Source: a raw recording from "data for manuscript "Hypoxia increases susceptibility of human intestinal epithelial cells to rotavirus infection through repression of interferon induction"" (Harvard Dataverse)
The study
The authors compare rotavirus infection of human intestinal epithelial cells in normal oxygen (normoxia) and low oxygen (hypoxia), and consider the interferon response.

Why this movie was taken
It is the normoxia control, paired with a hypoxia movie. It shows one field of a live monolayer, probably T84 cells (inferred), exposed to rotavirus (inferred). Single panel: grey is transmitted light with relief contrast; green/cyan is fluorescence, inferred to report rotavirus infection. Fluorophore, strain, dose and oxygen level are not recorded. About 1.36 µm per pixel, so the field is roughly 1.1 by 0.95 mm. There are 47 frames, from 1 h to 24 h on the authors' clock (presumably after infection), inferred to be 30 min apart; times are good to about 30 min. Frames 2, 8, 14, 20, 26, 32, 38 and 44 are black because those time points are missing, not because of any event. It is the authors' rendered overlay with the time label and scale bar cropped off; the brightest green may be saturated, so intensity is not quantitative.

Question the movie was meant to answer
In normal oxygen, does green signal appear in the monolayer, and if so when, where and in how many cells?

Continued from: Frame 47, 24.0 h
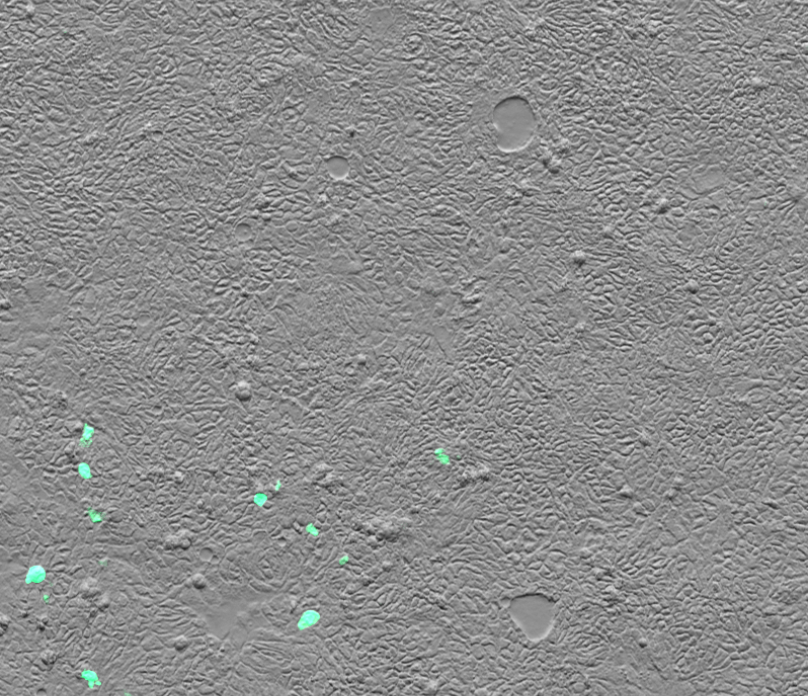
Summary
A confluent intestinal epithelium, probably T84, supports sparse rotavirus infection in this movie. Rotavirus is known to transcribe its RNA inside entering particles and replicate in viroplasms. The reporter, inferred to mark infection, shows only scattered specks at 1–4 h, probably background. The first convincing pair of patches appears at 6.5–7 h; a compact body fluorescent by 5 h, which later shrank and vanished, may have been a dying cell. More cells then become positive singly, reaching about nine sites by 11.5 h and twelve by 14 h.

From 12.5 h infected cells retract, round or fragment, and from about 14.5 h many vanish, consistent with extrusion or lysis. Replacements keep the count near a dozen until 24 h. The fourteen or so sites first detected from 15 h lie a median of about 40 µm from a cell lost in the preceding six hours, against about 100 µm for random places in the same region. That favours limited local spread, as in MA104 cells, where a second round surrounds dead cells within 2–4 h [PMC11854656]; patchy susceptibility could also cluster them. No expanding focus forms. Most of the sheet stays intact, while non-fluorescent cavities open and close without an evident link to infection.

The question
Yes: fluorescence appears in the monolayer, convincingly from 6.5–7 h, possibly from 5 h. It marks about a dozen sites at once from 14 h onward, among probably thousands of cells, and nearly thirty in total because lost cells are replaced. They lie mostly in one region, with a few exceptions such as the distant positive at 15 h. The 1, 9.5, 15, 18.5 and 24 h frames show this course. The movie answers when, where and roughly how many clearly for this field. It answers only partly for normoxia generally: there is one field, no replicate, and the reporter, dose and oxygen level are unrecorded. The paired hypoxia field starts similarly but keeps accumulating, to about 60 positive sites by 24 h. With one field each that contrast is suggestive, not proof of oxygen's effect, and neither movie reports interferon.

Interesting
1. Infected cells disappear without obvious holes, as the long cell does by 14.5 h. Neighbours may seal the sheet during extrusion, possibly keeping the barrier intact. The loss is clear, the route uncertain. Five-minute imaging with membrane and caspase reporters, plus barrier resistance measurements, would separate extrusion from lysis.

2. Detectable lifetimes vary widely, from about four hours in the isolated cell to eleven in the cell by the smooth patch, and more than fifteen in a compact cell near the lower edge that is still positive at 24 h. Cells may differ in viral load, stress tolerance or interferon response. I am fairly sure of the variation, although half-hour sampling and the detection threshold limit timing. Single-cell tracking with viral RNA and interferon reporters would test it.

3. Some cavities are transient, while one persists from 4 h to the end, growing from about 50 by 55 µm at 7 h to about 55 by 75 µm, and another large one opens from about 17.5 h and stays. They may be domes of transported fluid or areas of detachment. Their presence is clear, their nature a guess. Confocal sections, transport inhibitors and an uninfected control would tell, including whether infection affects them.

